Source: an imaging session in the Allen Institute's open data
# The eye moves when the mouse runs, and four visual areas respond differently

This mouse had nothing to do. She had been trained to lick for a reward whenever one photograph gave way to another, but on this day the reward spout was withdrawn. She spent the session sitting, sprinting and sitting again, and nearly every sprint was framed by two eye movements. Her eye jumped sideways just before the wheel turned, stayed there while she ran, and jumped back when she stopped.

That habit exposes a division of labour in her visual cortex. Three areas responded to the pictures more than twice as strongly while she ran. In a fourth, the anteromedial area, most cells gained nothing from steady running, and some reported the eye's jumps and their direction. In primary visual cortex, much of what looked like an effect of running on picture preference came from where the eye was pointing.

## The circuit and the experiment

Primary visual cortex (V1) receives the retinal image through the thalamus and passes it to a ring of higher areas. The lateromedial area (LM) is its nearest partner. The anterolateral (AL) and anteromedial (AM) areas belong to the dorsal stream, which is associated with motion and the guidance of action. These areas also receive input from the pulvinar, a thalamic nucleus known to carry signals about rapid eye movements, or saccades.

Calcium signals were recorded from 652 excitatory neurons at once, about 11 times a second, in one five-month-old, head-fixed female. There were 209 cells in V1, 127 in LM, 132 in AL and 184 in AM. All four areas were sampled at a depth of 275–300 µm, and V1 and AM also at 175 µm. "Activity" below means firing inferred from calcium, with each cell scaled to its own average; saccade responses and picture patterns use the calcium signal itself.

For an hour, one of eight pictures appeared for a quarter of a second every three quarters of a second. It repeated until another replaced it, which happened 354 times, and 174 flashes were omitted. Five minutes of blank grey screen came before and after, and a short repeated film ended the session. The mouse had seen these pictures in 32 earlier sessions, and this was her first passive one.

About seven in ten cells in V1, LM and AL distinguished among the pictures, against 32% in AM. A changed picture evoked 1.9 times the activity of the preceding repeat in V1, about 2.5 times in LM and AL, and 1.5 times in AM. All measurements are from this one session; other work is cited by name.

## 1. AM marks the start and end of a sprint

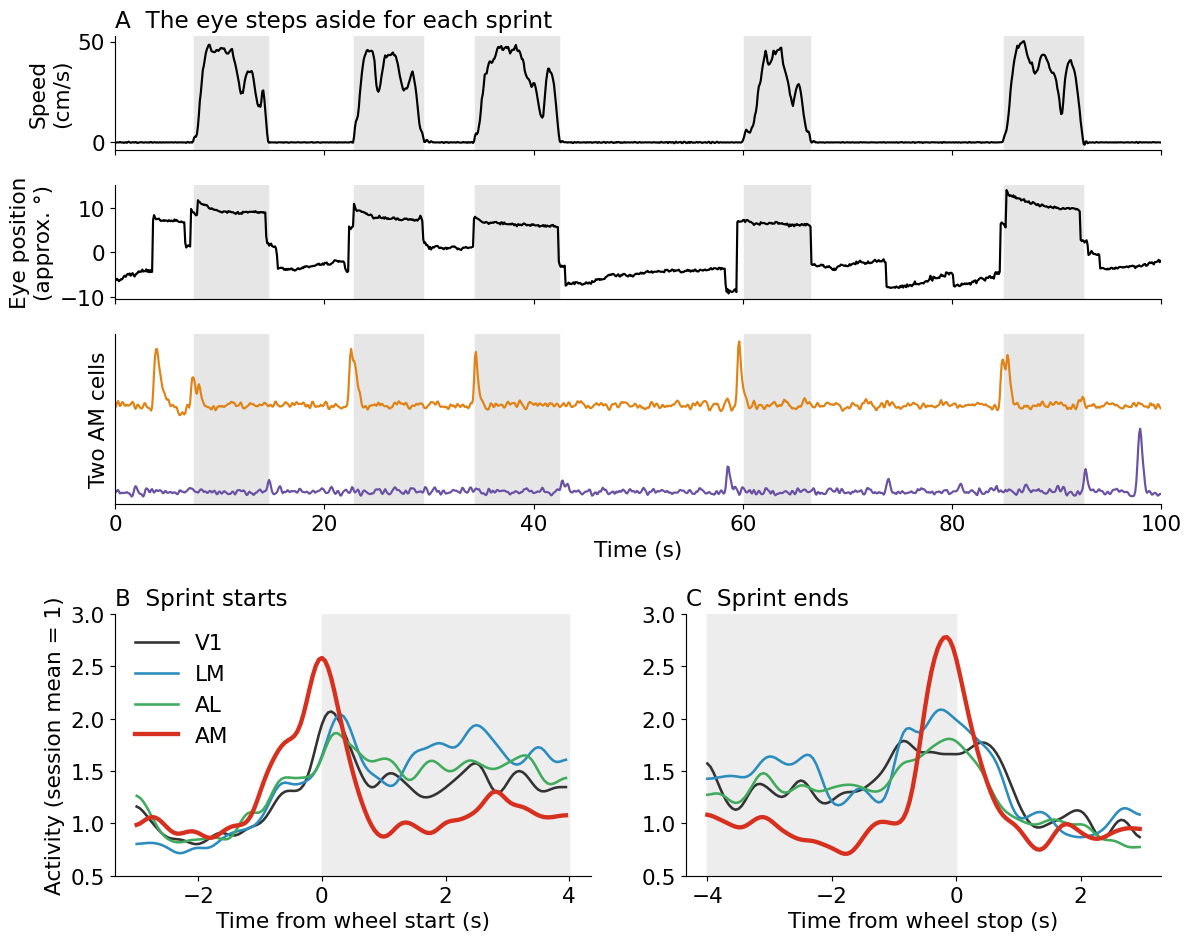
*Grey shading marks running. The upper AM cell fires when the eye jumps outward (towards its running position), even without a sprint; the lower one prefers jumps back.*

The mouse made 105 sprints, typically lasting 7.5 seconds and reaching 50 cm/s. Of 95 clean starts, 86 had a saccade in the same direction within a second, where chance would give about one in ten. This outward saccade typically led the wheel by 0.11 seconds. Of 97 clean stops, 87 had a return saccade. During running the eye sat roughly 6–8° from its resting position, an uncalibrated estimate.

All four areas became more active before the wheel moved. In the last half second, activity in AM was 2.2 times its earlier level, and in the others 1.5 to 1.8 times. Then the areas parted. During steady running among the pictures, activity stayed at 1.7 times its resting level in V1, 2.1 times in LM and 1.8 times in AL. AM fell back to 0.9 times, and burst again as the mouse stopped.

AM's flat average hides a split: running reliably excited 14% of its cells and suppressed 16%. The typical AM cell halved its firing, but five very active cells rose so steeply that the area's unscaled total grew 1.8-fold. In LM, 37% were excited and 5% suppressed. Depth mattered too. The deeper V1 cells doubled their overall activity, while the shallower ones did not change. In AM the deeper cells rose by 18% and the shallower ones fell by about two thirds.

The likely explanation is that movement reaches these areas in two forms: a lasting change of state, which mainly benefits V1, LM and AL, and a brief signal at each transition, which is strongest in AM.

## 2. AM cells report saccades and their direction

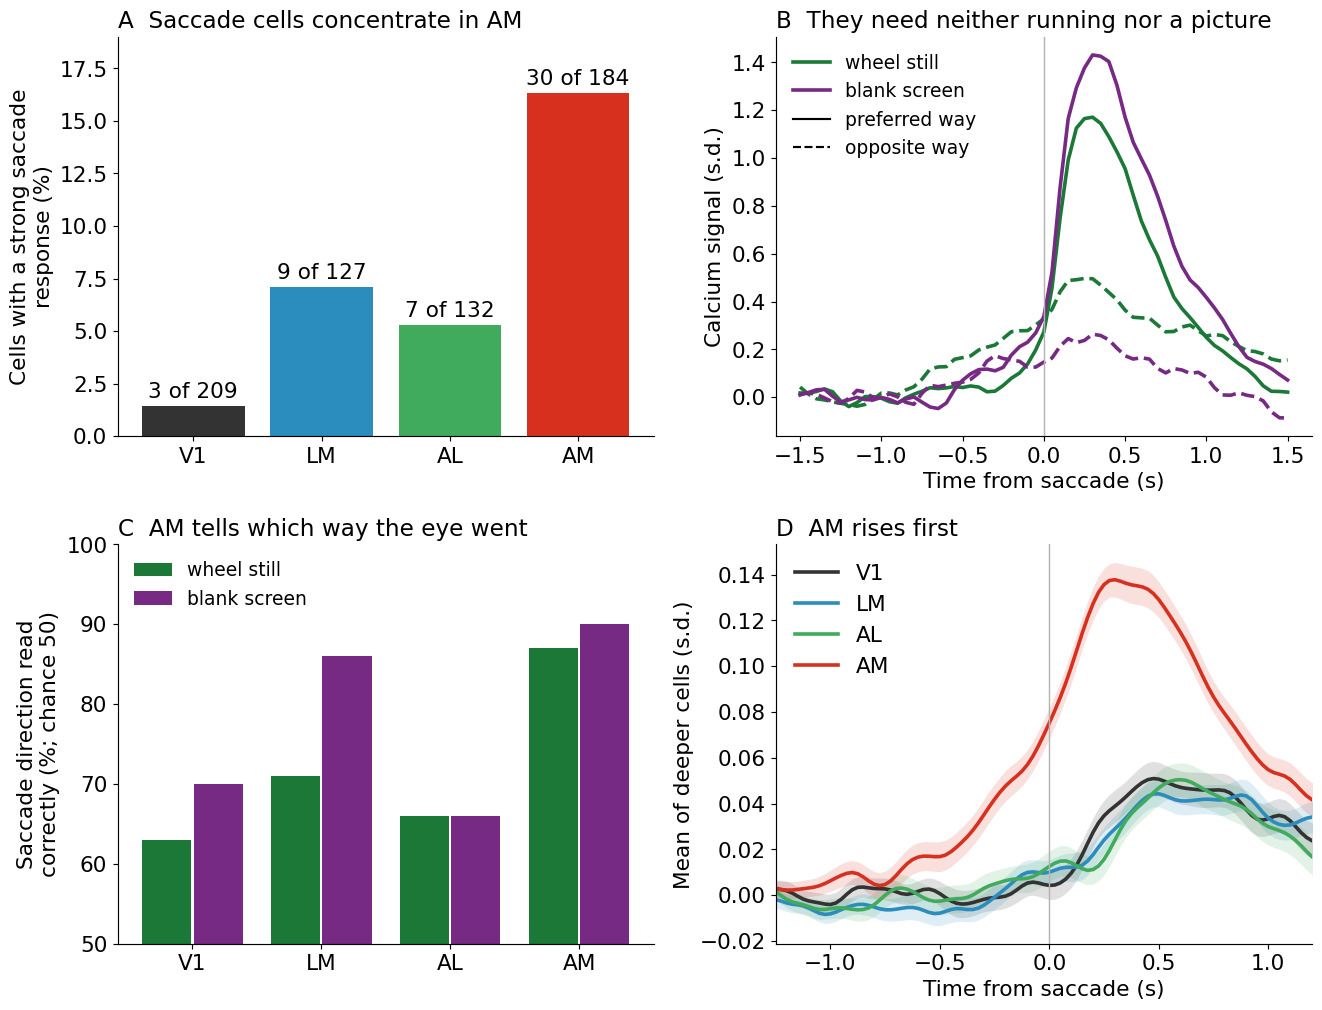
*Signals are in standard deviations (s.d.) of each cell's own fluctuations. Panels B and C use saccades that played no part in choosing the cells or training the readout. Panel D has the glow of surrounding axons and dendrites removed.*

Across 518 saccades, 30 AM cells (16%) responded strongly, meaning that their average response to one direction exceeded half a standard deviation. Only 7% of LM cells, 5% of AL cells and 1% of V1 cells did so. No cell qualified at shifted, false saccade times. With the surrounding glow fully removed, the contrast remained: 12% in AM and 1% in V1. V1 and LM did respond, but diffusely: their overall activity rose about 1.5- to 2-fold after a saccade, nearly as much as AM's.

Twenty-four of the 30 AM cells preferred the return direction. A typical one produced 46% of its activity in the 13% of the time that lay around saccades. Averaged over pictures, flashes drove only two of the 30 and suppressed 15.

These cells did not simply signal starting and stopping. The mouse made 111 saccades with the wheel still, and the cells responded to their preferred direction at about three quarters of the usual strength, and somewhat less selectively. A readout of 120 AM cells, trained on saccades made around running, gave the direction of the stationary ones with 87% accuracy. Equal numbers of V1, LM and AL cells gave 63%, 71% and 66%.

A picture sweeping across the retina was not needed either. The response was 1.15 s.d. on the blank screen and 0.85 s.d. when a picture was showing. AM gave the direction of blank-screen saccades with 90% accuracy, though here LM did about as well (86%). The screen's edges remained visible, so some retinal contribution is possible.

A large survey found saccade responses in about 9% of visual cortical neurons, more often in dorsal areas including AL and AM (King and colleagues, 2023). In this mouse AM stood well apart from AL. In V1, direction-specific saccade responses survive silencing of the retina and depend on the pulvinar (Miura and Scanziani, 2022). A stronger version of that input is a plausible source of the AM signal, though this recording cannot identify it.

## 3. AM rises before the eye moves

The deeper AM cells reached a quarter of their peak response 0.2–0.3 seconds before the saccade. The deeper V1 cells reached that point 0.10–0.15 seconds after it. The early rise in AM also appeared on the blank screen and with the wheel still. It was small and thinly spread, being individually detectable in only 5% of AM cells.

It is tempting to call this a plan to move the eye, but the early activity did not predict the direction of stationary saccades (48% correct). It was largest before the return saccades that ended sprints, when the mouse was already braking. Tiny movements of the brain, which betray bodily effort, explained little of it (correlation at most 0.3). With the wheel still, inferred firing rose early in LM and AL at least as much as in AM, so AM's lead is clearest around sprints.

Head-fixed mice begin trying to turn the head 100–200 milliseconds before a spontaneous saccade (Zahler and colleagues, 2021). My guess is that AM first registers a change in what the body is doing, and then receives a sharper, directional signal as the gaze shifts. Neck muscles were not recorded, so even the directional signal could concern the head as well as the eye.

## 4. Running sets the strength of the response, and gaze shifts its pattern

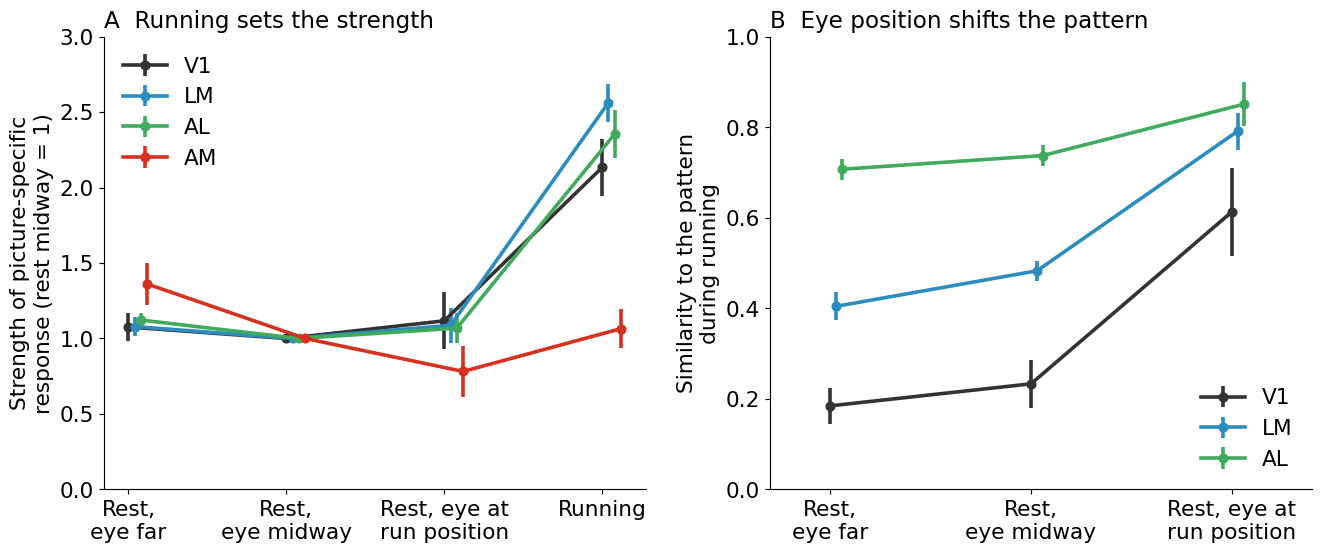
*"Far" and "midway" are roughly 12° and 8° from the eye's running position. Similarity is a correlation corrected for trial noise, so 1 means the same cells prefer the same pictures. Bars are standard errors.*

Running enlarged the picture-specific response, the part that differs from one picture to another, by 2.1 times in V1, 2.6 times in LM and 2.4 times in AL. In AM the factor was 1.1. The picture on a single flash could be identified from LM cells 55% of the time at rest and 83% during running, where chance is 12.5%. AM gave 29% in both states.

Running also appeared to change which cells liked which pictures. In V1, the pattern during running had a similarity of only 0.23 to the pattern at rest with the eye midway. Slow drift cannot explain this, because resting patterns from the first and second half-hours had a similarity of 0.88.

The mouse supplied a control. For 446 flashes, mostly in two long rests, she sat still with her eye close to its running position. Her pupil was then 24% narrower than during running, a sign of low arousal. Responses stayed at their weak resting strength, about 1.1 times the usual level. Yet the pattern moved towards the running one: similarity rose to 0.61 in V1, and from 0.48 to 0.79 in LM. AL was tolerant throughout, moving only from 0.74 to 0.85.

So the running state supplied the amplification, while eye position accounted for much, though not all, of the change in which cells responded.

The geometry makes this plausible. Receptive fields, the patches of the scene that cells see, measure about 9° across in V1 and 12° in LM in anaesthetised mice, and generally grow in higher areas (D'Souza and colleagues, 2022). A shift of 6–8° could hand a V1 cell a largely different piece of the photograph. Field size cannot be the whole story, however. AM has large fields in that study, yet its weak picture pattern here also differed between rest and running (similarity 0.32).

The amplification itself is well known in V1. It is often attributed to a release from inhibition, although that account is disputed and the effect depends on visual input (Pakan and colleagues, 2016). Consistent with that dependence, the 44 seconds of steady running on a blank screen did not raise activity in V1 or LM, although AL rose 1.4-fold.

## 5. A change or a pause revives the response more than a saccade does

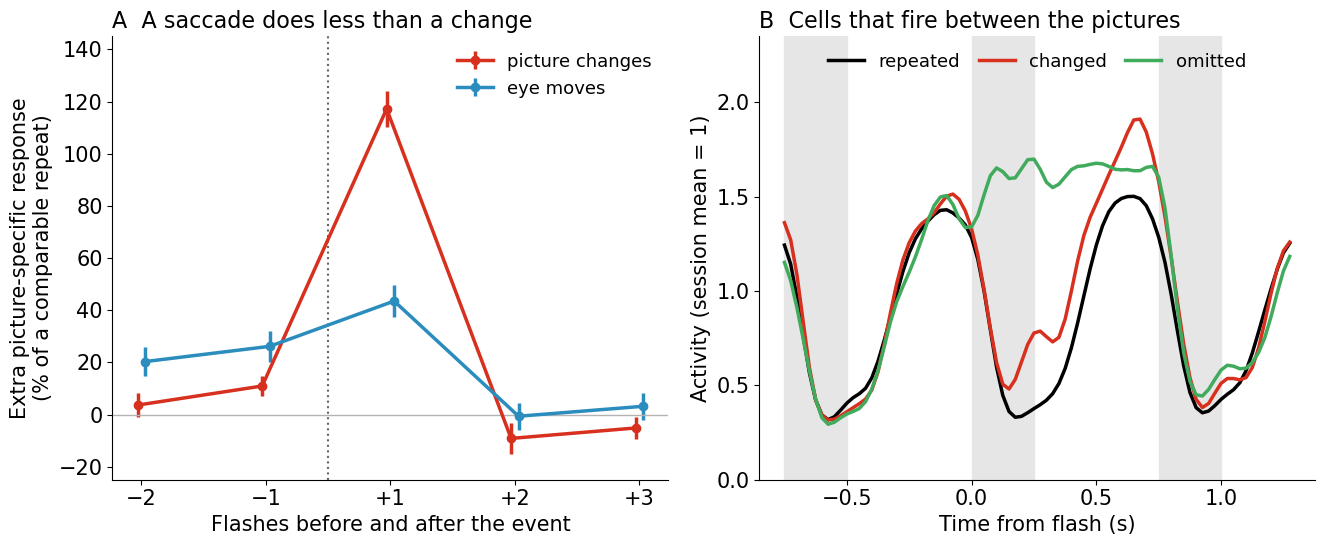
*Left: V1, LM and AL together, compared with repeats at similar speed, pupil size and eye position; bars are standard errors. Right: the cells of the next section, with surrounding glow removed; grey bands mark scheduled flashes.*

The cortex adapted to a picture in a single flash. A change raised the picture-specific response in V1, LM and AL by 117%, and the excess was gone at the first repeat. A longer rest restored much of it: after an omitted flash, the response was 85% larger. The simplest mechanism is that repetition weakens the inputs a picture has just used. A new picture recruits fresh inputs, and a pause lets the old ones recover.

A saccade might be expected to act like a change, because it moves the picture onto fresh retina. It did less than half as much. When the eye moved during the grey gap before a repeat, as it did 217 times, the picture-specific response to that flash was 43% larger than usual. By the next flash it was back to normal.

Much of that boost may not come from the new view. The two flashes before the saccade were already 20% and 26% stronger, and larger saccades did not give a reliably larger boost. When the pupil was widening at rest, with no saccade, responses rose by a similar 36%. Saccades therefore seem to arrive within brief surges of arousal that amplify the picture response. Release from adaptation may add to this, but the session does not establish it.

## 6. One cell in five fires between the pictures

In all, 122 cells (19%) were more active late in the grey gap than during the picture. They made up 14% of V1, 23% of LM, 22% of AL and 19% of AM, and were rarer in the shallow fields.

Most could be identified from half the trials alone. In the other half, a repeated picture cut their activity by about 70%, from 1.4 to 0.4 times their session average. A changed picture silenced them just as quickly but let go sooner. A quarter of a second after it appeared, their activity was back at 0.7, twice the level during a repeat. A change may send them delayed excitation, or repetition may prolong their inhibition.

Their firing in the gap carried a trace of the vanished picture. It was three times as strong after a cell's two most effective pictures as after the other six.

When a flash was omitted, the usual dip never came and their activity stayed high, at about 1.6. This can look like a response to the missing picture, but no single cell's inferred firing rose reliably above its level just before the omission. Nor was it simply a return to baseline: at rest, it exceeded their activity on a long blank screen by about 60%. A rebound from the previous picture, continuing uninterrupted, could explain it. Electrical recordings in the same task likewise show firing that runs unbroken through omissions (Nitzan and Buzsáki, 2025).

## 7. Shared fluctuations follow movement and persist at rest

The timing of saccades predicted 14% of the flash-to-flash variation in AM's total activity. Picture identity, changes and omissions together predicted 1%. Saccades also did better than the pictures in V1 (10% against 6%) and LM (13% against 6%), though not in AL (7% against 11%). Outside AM this need not reflect gaze, since running predicted at least as much (11–16%). And for four in five individual cells in V1, LM and AL, the pictures predicted more than saccades did.

With the mouse still and the eye steady, the areas continued to fluctuate together. Pairs of cells were barely correlated, at about 0.01, but the summed activities of V1, LM and AL correlated at 0.45–0.48. AM followed them more loosely, at 0.28–0.36. With all surrounding glow removed, these correlations fell to 0.2–0.3 and AM was less distinct.

AM's saccade cells remained a group even then. Their pairwise correlation was 0.04, against 0.006 among other deep AM cells, and it was positive even between cells preferring opposite directions. They probably share an input that also varies between saccades, perhaps with small postural efforts that never move the eye.

## 8. A picture change still makes the mouse brake

Although no reward was possible, changes still reached behaviour. On 54 occasions the picture changed while the mouse was running. She halved her speed within a second on 52% of them, against 16% of repeats and one of 17 omissions. Slowing began about 0.2 seconds after the change and was no rarer in the second half-hour. She also braked on 8 of 20 occasions when the old picture returned after an omission, so a strong visual response may be enough.

Larger early responses in V1, AL and AM went with harder braking, with rank correlations of 0.3–0.5; the link was unreliable in LM. These responses overlap the beginning of the slowdown, so they need not be its cause. The braking may be a remnant of a trained habit of stopping to lick, or a simple orienting reflex.

## How far this extends

Each area was sampled at one small site in one animal, and the sites may have viewed different parts of the screen. The tight coupling of eye and legs may also be this mouse's own habit. Within those limits, the session separates three things that arrive together when a mouse runs: stronger picture responses in V1, LM and AL, a displaced view that changes which V1 cells respond, and a brief report of the gaze shift that is sharpest in AM.

